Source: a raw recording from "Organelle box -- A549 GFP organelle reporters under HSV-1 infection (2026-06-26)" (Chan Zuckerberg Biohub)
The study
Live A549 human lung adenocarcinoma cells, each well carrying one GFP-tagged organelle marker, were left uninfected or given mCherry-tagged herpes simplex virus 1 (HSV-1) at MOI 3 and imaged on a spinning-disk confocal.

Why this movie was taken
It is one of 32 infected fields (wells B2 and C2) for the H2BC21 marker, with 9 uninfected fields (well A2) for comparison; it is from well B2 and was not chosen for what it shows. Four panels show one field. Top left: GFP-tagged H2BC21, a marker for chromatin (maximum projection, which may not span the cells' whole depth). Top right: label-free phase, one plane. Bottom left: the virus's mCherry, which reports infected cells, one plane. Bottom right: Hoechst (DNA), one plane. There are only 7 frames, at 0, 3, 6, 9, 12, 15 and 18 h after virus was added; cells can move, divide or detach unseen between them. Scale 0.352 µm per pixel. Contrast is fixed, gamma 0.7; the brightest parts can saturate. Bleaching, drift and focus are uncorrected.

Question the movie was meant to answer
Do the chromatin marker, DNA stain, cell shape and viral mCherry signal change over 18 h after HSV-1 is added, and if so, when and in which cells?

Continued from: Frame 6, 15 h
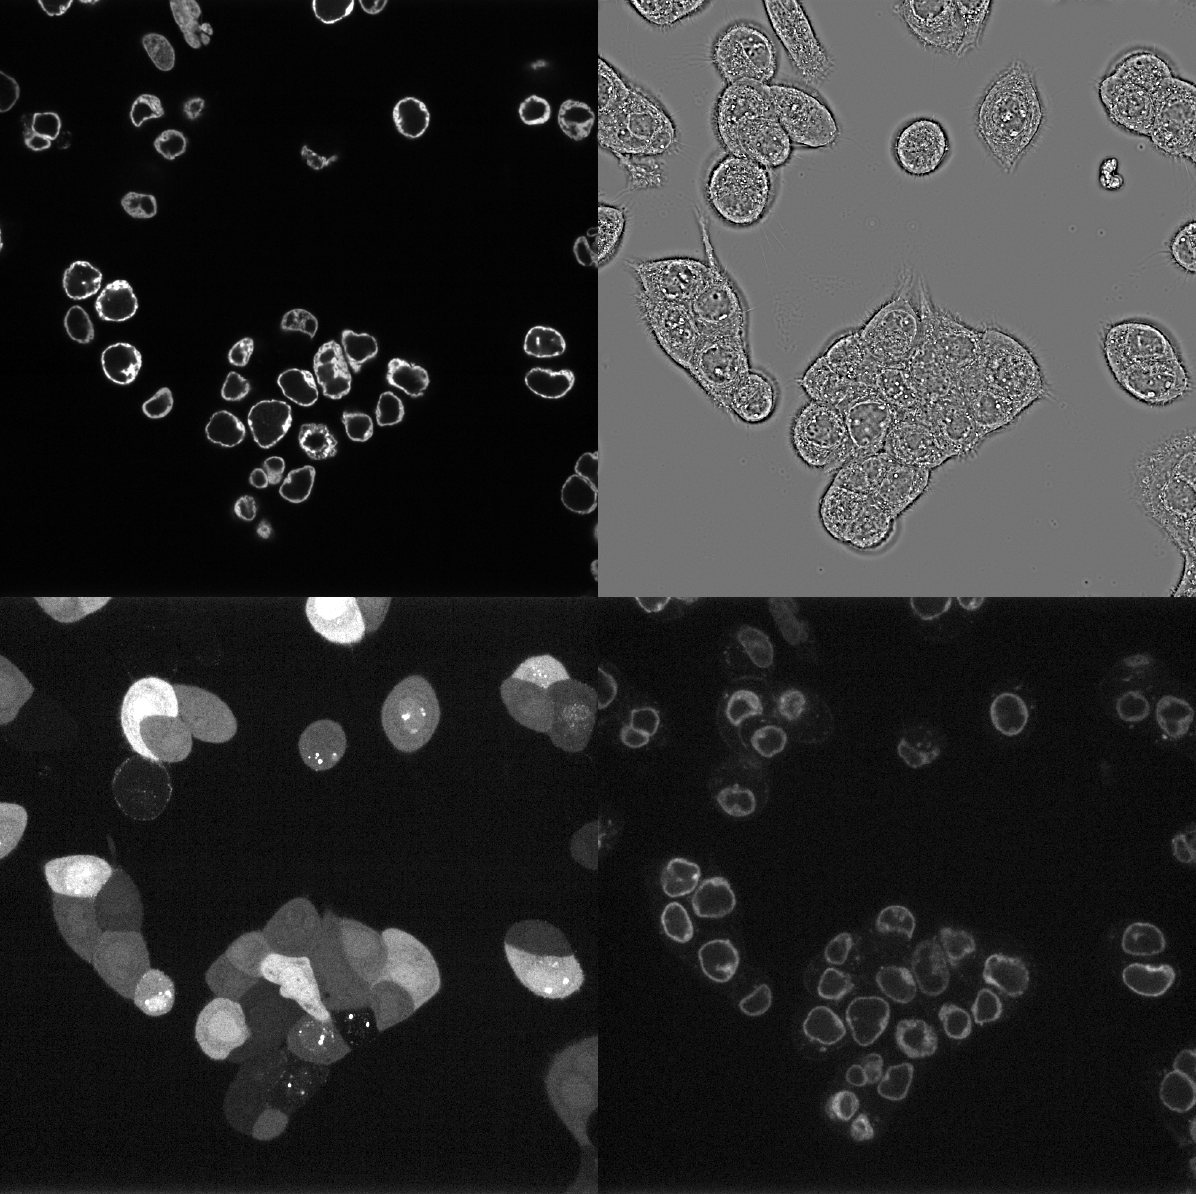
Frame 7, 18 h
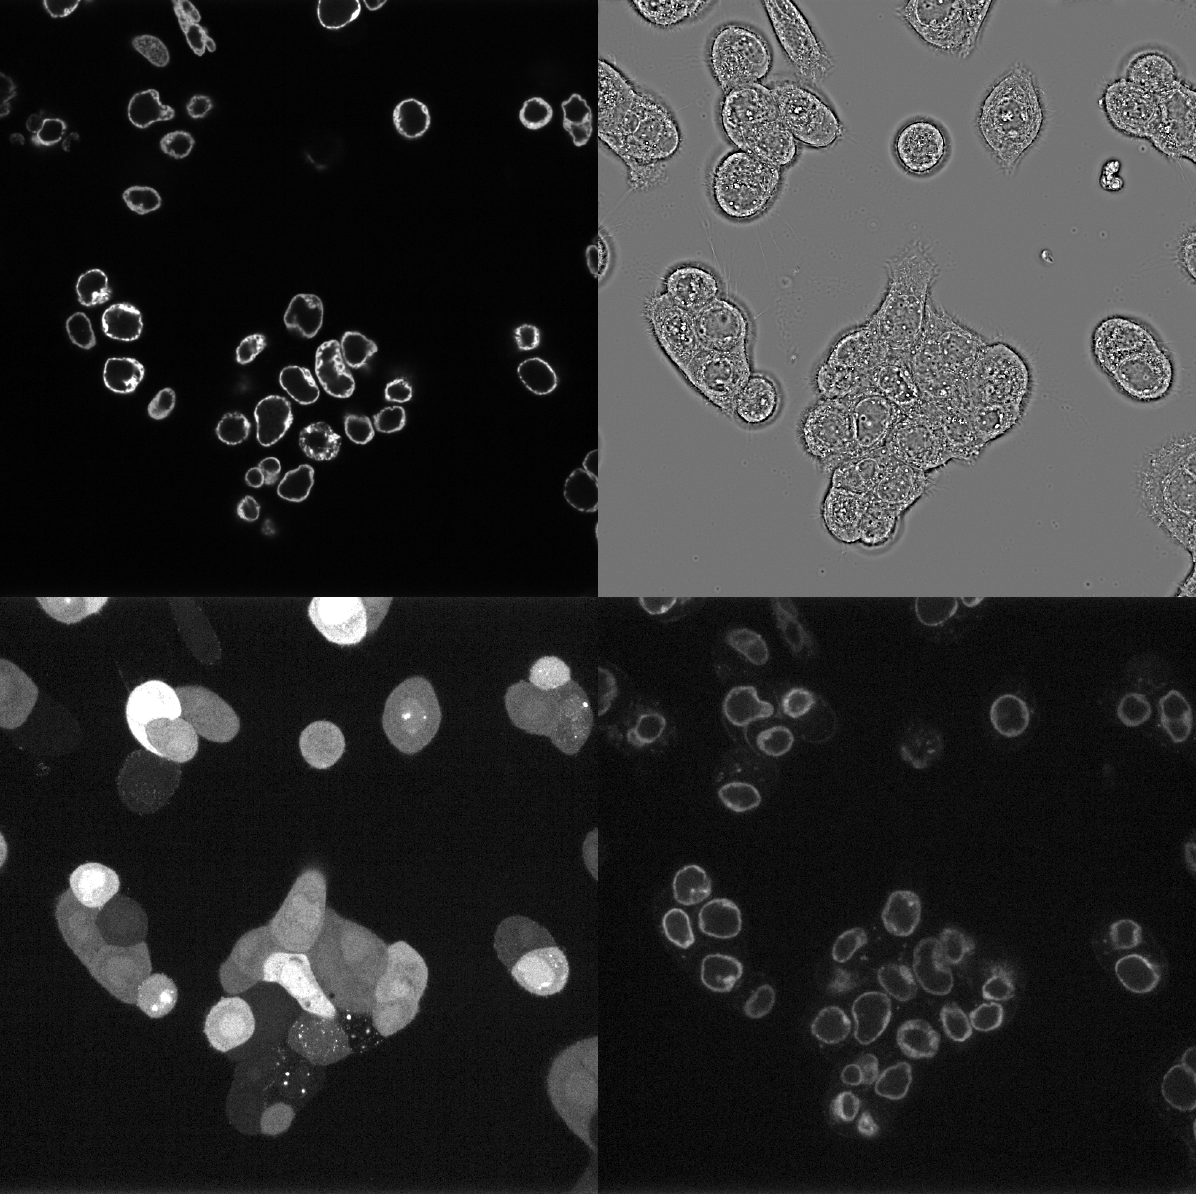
Infection has now reached nearly every visible cell, and a few nuclei can no longer be followed in the chromatin marker. The isolated round cell, mCherry-positive only since 12 h, has lost most of its H2B signal, yet a Hoechst crescent persists with specks that were already there at 15 h. A nucleus at the island's left flank has dropped out of H2B while its Hoechst remains as a blur, and the rounded top cell of the right-hand upper cluster, infected since 3 h, has lost both. All three cells keep bright mCherry. Because a left-hand nucleus nearly vanished at 6 h and was back at 9 h, these nuclei may simply have moved out of the imaged depth; chromatin loss is possible but not shown. The round cell's mCherry puncta are also gone from the imaged plane, so they have dispersed or moved.

Slow cells are still converting: the elongated cell at the top has developed nuclear voids and faint mCherry. Below the upper-left cluster, a patchy nucleus has become a clean rim as edge puncta gave way to diffuse mCherry.

Late shape change varies. The right-hand pair has rounded further and its fainter cell's nucleus has shrunk, as has one at the island's right edge. The cell at the island's top instead stretches outward, despite brighter mCherry and a larger void. The kidney-shaped nucleus remains textured and mCherry-negative. Most infected cells stay attached, so widespread lysis has not occurred by 18 h.

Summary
HSV-1 turned these A549 nuclei from filled chromatin into thin peripheral shells, cell by cell. At 0 h, H2B and Hoechst filled the nuclei and no mCherry was detectable. By 3 h, four cells had faint mCherry and a few nuclei had voids. By 6 h, the spindle-shaped loner had one dominant cavity. By 9 h, most of the field was affected, and the large central island nucleus had gone from textured to two cavities, which merged by 12 h. Slower cells converted through 18 h, leaving the kidney-shaped nucleus as a clear exception. HSV-1 is known to replicate DNA in compartments that marginate host chromatin (PMC6832731); these probably occupy the voids, though nothing here labels them. Differences in viral dose, entry or host state could explain the asynchrony, and later secondary infection is possible. The sheet broke into compact clusters and lost spread area, though single cells elongated again or stayed flat. Most remained attached at 18 h, so nuclear takeover came well before any widespread lysis.

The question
Largely answered for chromatin and reporter, partly for shape. Hollow nuclei rise from about a sixth of those scored at 3 h to a quarter at 6 h, two-thirds at 9 h and nearly all from 12 h; mCherry-positive cells follow a similar course. Three uninfected fields show neither chromatin rims across the population nor mCherry; an infected field from another well repeats both. Cell cover falls here from 58% to 39%, and falls in the other infected field, but rises in the uninfected fields from about 60% to 82–88% while their cells divide and nuclei increase by half or more. Contraction and lack of growth therefore go with infection, although rounding in any one cell does not prove it. Hoechst dims in uninfected cells too, so its dimming is not a viral effect; its move to the rim is. Three-hour gaps limit timing and tracking, and all control fields come from one well.

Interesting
1. Chromatin displacement can precede detectable reporter. The isolated cell at 3 h and the later isolated round cell at 9 h had H2B voids with mCherry near background, and both were positive one frame later; in the right-hand pair both changes appeared together by 12 h. I am fairly confident of the order in the first two, less so of the cause: late reporter expression or limited sensitivity, with nucleoli as a possible contributor to early voids. Imaging every 15 minutes with an ICP8 or ICP4 marker, with and without a viral polymerase inhibitor, would test it.

2. mCherry puncta and diffuse signal can separate. One lower-right island cell shows mainly puncta over weak diffuse signal at 15 and 18 h, while the isolated round cell loses its puncta from the imaged plane as diffuse signal rises. They could be viral assemblies, aggregates or taken-up material; confidence in their identity is low. Z-stacks, capsid staining and correlative electron microscopy would help.

3. Three cells nearly lost H2B by 18 h yet kept bright mCherry; Hoechst persisted in two, as a crescent in the isolated round cell and a blur at the island's left flank. Nuclei lifting out of the imaged depth is at least as likely as chromatin breakdown, because one nucleus vanished at 6 h and returned at 9 h. Full-depth z-stacks with lamin, caspase and membrane-permeability reporters could decide.

